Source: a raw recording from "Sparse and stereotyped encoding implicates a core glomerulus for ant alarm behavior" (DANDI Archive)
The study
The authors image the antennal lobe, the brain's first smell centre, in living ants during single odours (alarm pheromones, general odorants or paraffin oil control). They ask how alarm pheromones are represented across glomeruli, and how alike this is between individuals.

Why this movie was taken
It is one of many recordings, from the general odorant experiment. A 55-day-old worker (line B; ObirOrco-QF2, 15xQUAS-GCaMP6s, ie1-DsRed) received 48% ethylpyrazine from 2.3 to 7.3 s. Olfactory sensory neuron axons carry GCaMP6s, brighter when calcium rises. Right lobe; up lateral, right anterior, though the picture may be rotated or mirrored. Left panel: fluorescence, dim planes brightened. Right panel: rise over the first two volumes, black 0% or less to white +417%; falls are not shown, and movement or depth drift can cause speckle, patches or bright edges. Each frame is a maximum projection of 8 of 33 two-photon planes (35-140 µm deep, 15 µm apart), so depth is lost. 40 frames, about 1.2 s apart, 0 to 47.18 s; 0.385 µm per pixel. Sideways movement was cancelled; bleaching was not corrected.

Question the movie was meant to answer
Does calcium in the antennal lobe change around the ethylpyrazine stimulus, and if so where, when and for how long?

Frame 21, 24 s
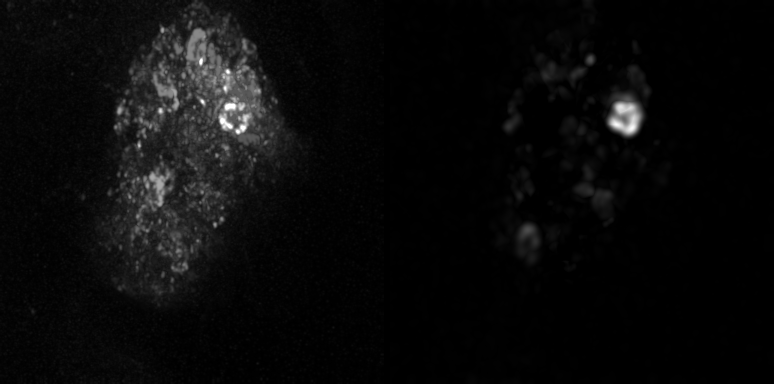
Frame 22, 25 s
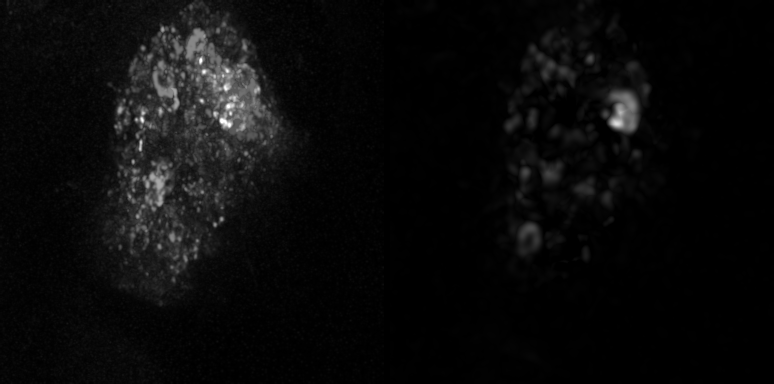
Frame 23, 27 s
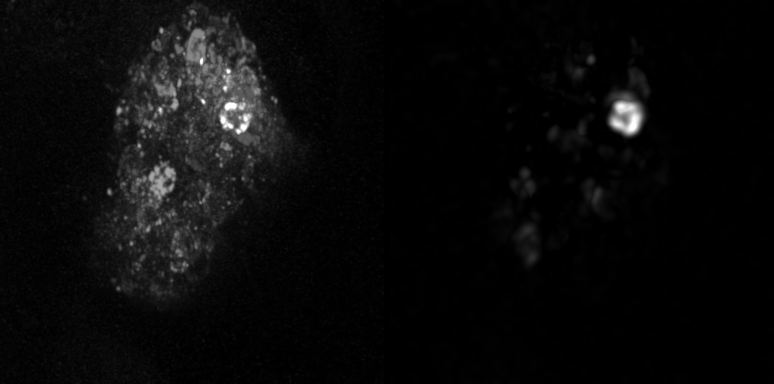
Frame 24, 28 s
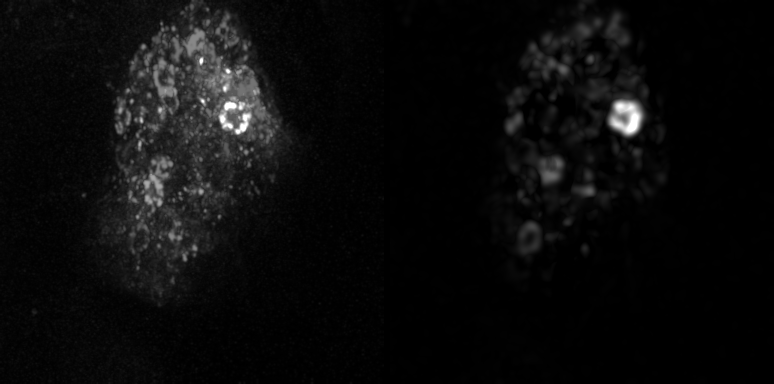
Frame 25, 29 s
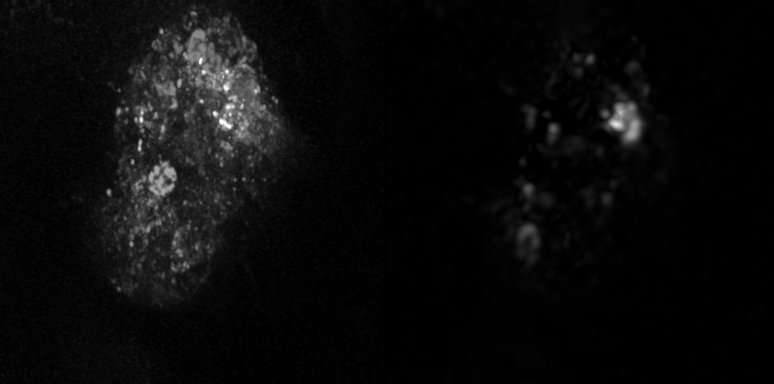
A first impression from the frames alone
The single strong glomerulus may be two stacked active bodies, or one with two lobes. Seen: a haze hugs one side of the closed rim at 24, 34, 36 and 42 s. When the brain shifts (25, 31, 38-40 s) it becomes a curved band reaching past the old rim and wrapping around a bright lobe in the core. Similar shapes return in similar views and the signal stays high, so the band is probably reproducible anatomy with a lasting response. Inference: it could be another level of the same shell, or a second responsive glomerulus partly missed by the 15 µm plane spacing. The summary says two other ants each show two strong glomeruli, so apparent variation between ants could partly come from sampling depth.

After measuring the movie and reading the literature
Extra band could be one glomerulus or two
In this one recording a curved band appears beside the brightest odour-responsive ball in an ant's smell centre whenever the brain shifts; most likely it is the same ball seen at another depth or misaligned, but the combined picture cannot rule out a second ball touching it.

The test that would settle this, looking at single planes, could not be run. Two substitute tests that first seemed to favour one body turned out not to be decisive.

In this ant, ethylpyrazine lights one small ball in the antennal lobe far more than anything else: about 305% when smoothed, against 59% for the next site. It looks like a ring, bright at the edge. The first reader saw a haze on one side that becomes a curved band when the brain moves, and asked whether a second active body lies above or below.

The band is there. The zone above the rim carries a 48-63% rise while the tissue is still, then 81-193% in six shifted frames, above the background in 6 of 6. The rest of the lobe also changes its view at those times. Five of the six views are alike and probably show one pose. The response lasts to the end of the movie.

I favour one glomerulus whose rind is cut at another depth, or misaligned, and added to itself by the maximum projection. The extra crescent appears above the rim in some shifts and below it in f25, and perhaps f37. Neighbouring tissue keeps leftover sideways shifts. The band joins the ring without a clear gap in 8 of 8 views, but a projection can fill gaps. The f38 arc has the rim's radius, but three other upper-band views fit a circle poorly and other bodies have similar radii. Shifted copies of the ring explain only 59-84% of the variance with one copy, and 65-88% with two, in f22, f27, f34 and f38.

Some evidence favours two units. The lower-left part of the ring stays bright in 5 of 7 shifted views while the rest changes. In 2 of 2 other recordings of this ant, a lower-left lobe fades faster than the arc beside it. Yet the apparently matching lobe in the main movie does not fade, matching is by eye, and uneven timing also occurs within bodies of other ants.

The wider idea, that missing this band in depth makes ants look different, is not supported. In 2 of 2 other ants the two strong bodies lie 33-36 µm apart sideways, against about 4 µm for the band. This ant has a weak site 31 µm away, but its identity is untested.

Seen: the band, its return in similar views, and its lasting brightness, in one movie. Untested: how many glomeruli there are. The projection, 15 µm plane spacing and per-plane alignment could together have produced the appearance. The nearest opened paper, PMC11265976, acknowledges motion artefacts in such projections.

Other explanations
(a) Second, touching glomerulus at another depth: about 18%. FOR: the lower-left lobe stays bright in 5 of 7 shifted views while the rest changes; ring copies fit incompletely. In 2 of 2 other recordings of this ant a lower-left lobe fades faster than the arc at similar depth index (slope per frame -0.027 vs -0.002 with ethylpyrazine; -0.064 vs -0.032 with 3-hexanone). AGAINST: in the main movie the apparently matching lobe does not fade (+0.005 +/- 0.005); matching is by eye; lobe-arc gaps vary widely (saddle 0.54-1.00), and 3-hexanone lights many overlapping sites.
(b) One glomerulus with two lobes or sub-bundles: about 12%. FOR: the top spot half-rises first in 3 of 3 same-ant movies (frames 5.82, 4.97, 5.31, versus right rim 6.47, 5.63, 5.42). AGAINST: clipping, and similar timing spread inside bodies of other ants.
(c) Baseline artefact alone, with no active tissue in the band: about 5%. FOR: f37's lower crescent does not exceed background. AGAINST: the upper band exceeds it in 6 of 6 views.
(d) Separate claim, that depth sampling of this band explains why other ants show two strong glomeruli: unlikely, about 5%. In 2 of 2 other ants the bodies lie about 33-36 µm apart sideways; the band is about 4 µm off. This ant has a weaker site 31 µm away (59% vs 305%), and its repeat one at 32 µm (22% vs 159%). Whether these are the same site is untested, and sampling could still affect that weaker site.

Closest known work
PMC11265976 (opened): nearest. Same species, sensor line, odour and method; acknowledges motion artefacts in projections and sums three adjacent planes per glomerulus. It concerns age and alarm-responsive glomeruli, not this glomerulus's shape.
PMC7318612 (opened, passages): axial shifts of several microns alter two-photon signals; same class of artefact, in mouse cortical synapses.
PMC8270923 (opened, passages): two activity patterns within single glomeruli of Xenopus tadpoles; like rival (b), but with direct evidence.
PMC2841603 (search opening only, not opened): odour maps in the ant Camponotus fellah.
Left as new: only the unproven possibility of two units at this site in one ant.

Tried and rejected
- Single planes: not available, so the first reader's refuting test could not be run.
- Band as a simple function of depth index: weak.
- Matching radius as proof of one shell: rejected, other bodies have similar radii.
- Smooth join as proof of one shell: not decisive, because the projection fills gaps and the control pair (lobe and arc in the same ant) ranges from 0.54 to 1.00.
- One or two shifted ring copies: better than no shift in the band views, but incomplete. The two-copy fit adds little in f32-34.
- Crease maps: creases arise at any overlap.
- Kinetic maps: similar unevenness in other ants, with drift.
- First residual-shift script failed on a version error, redone in a check.
- rec_16001967 not opened.

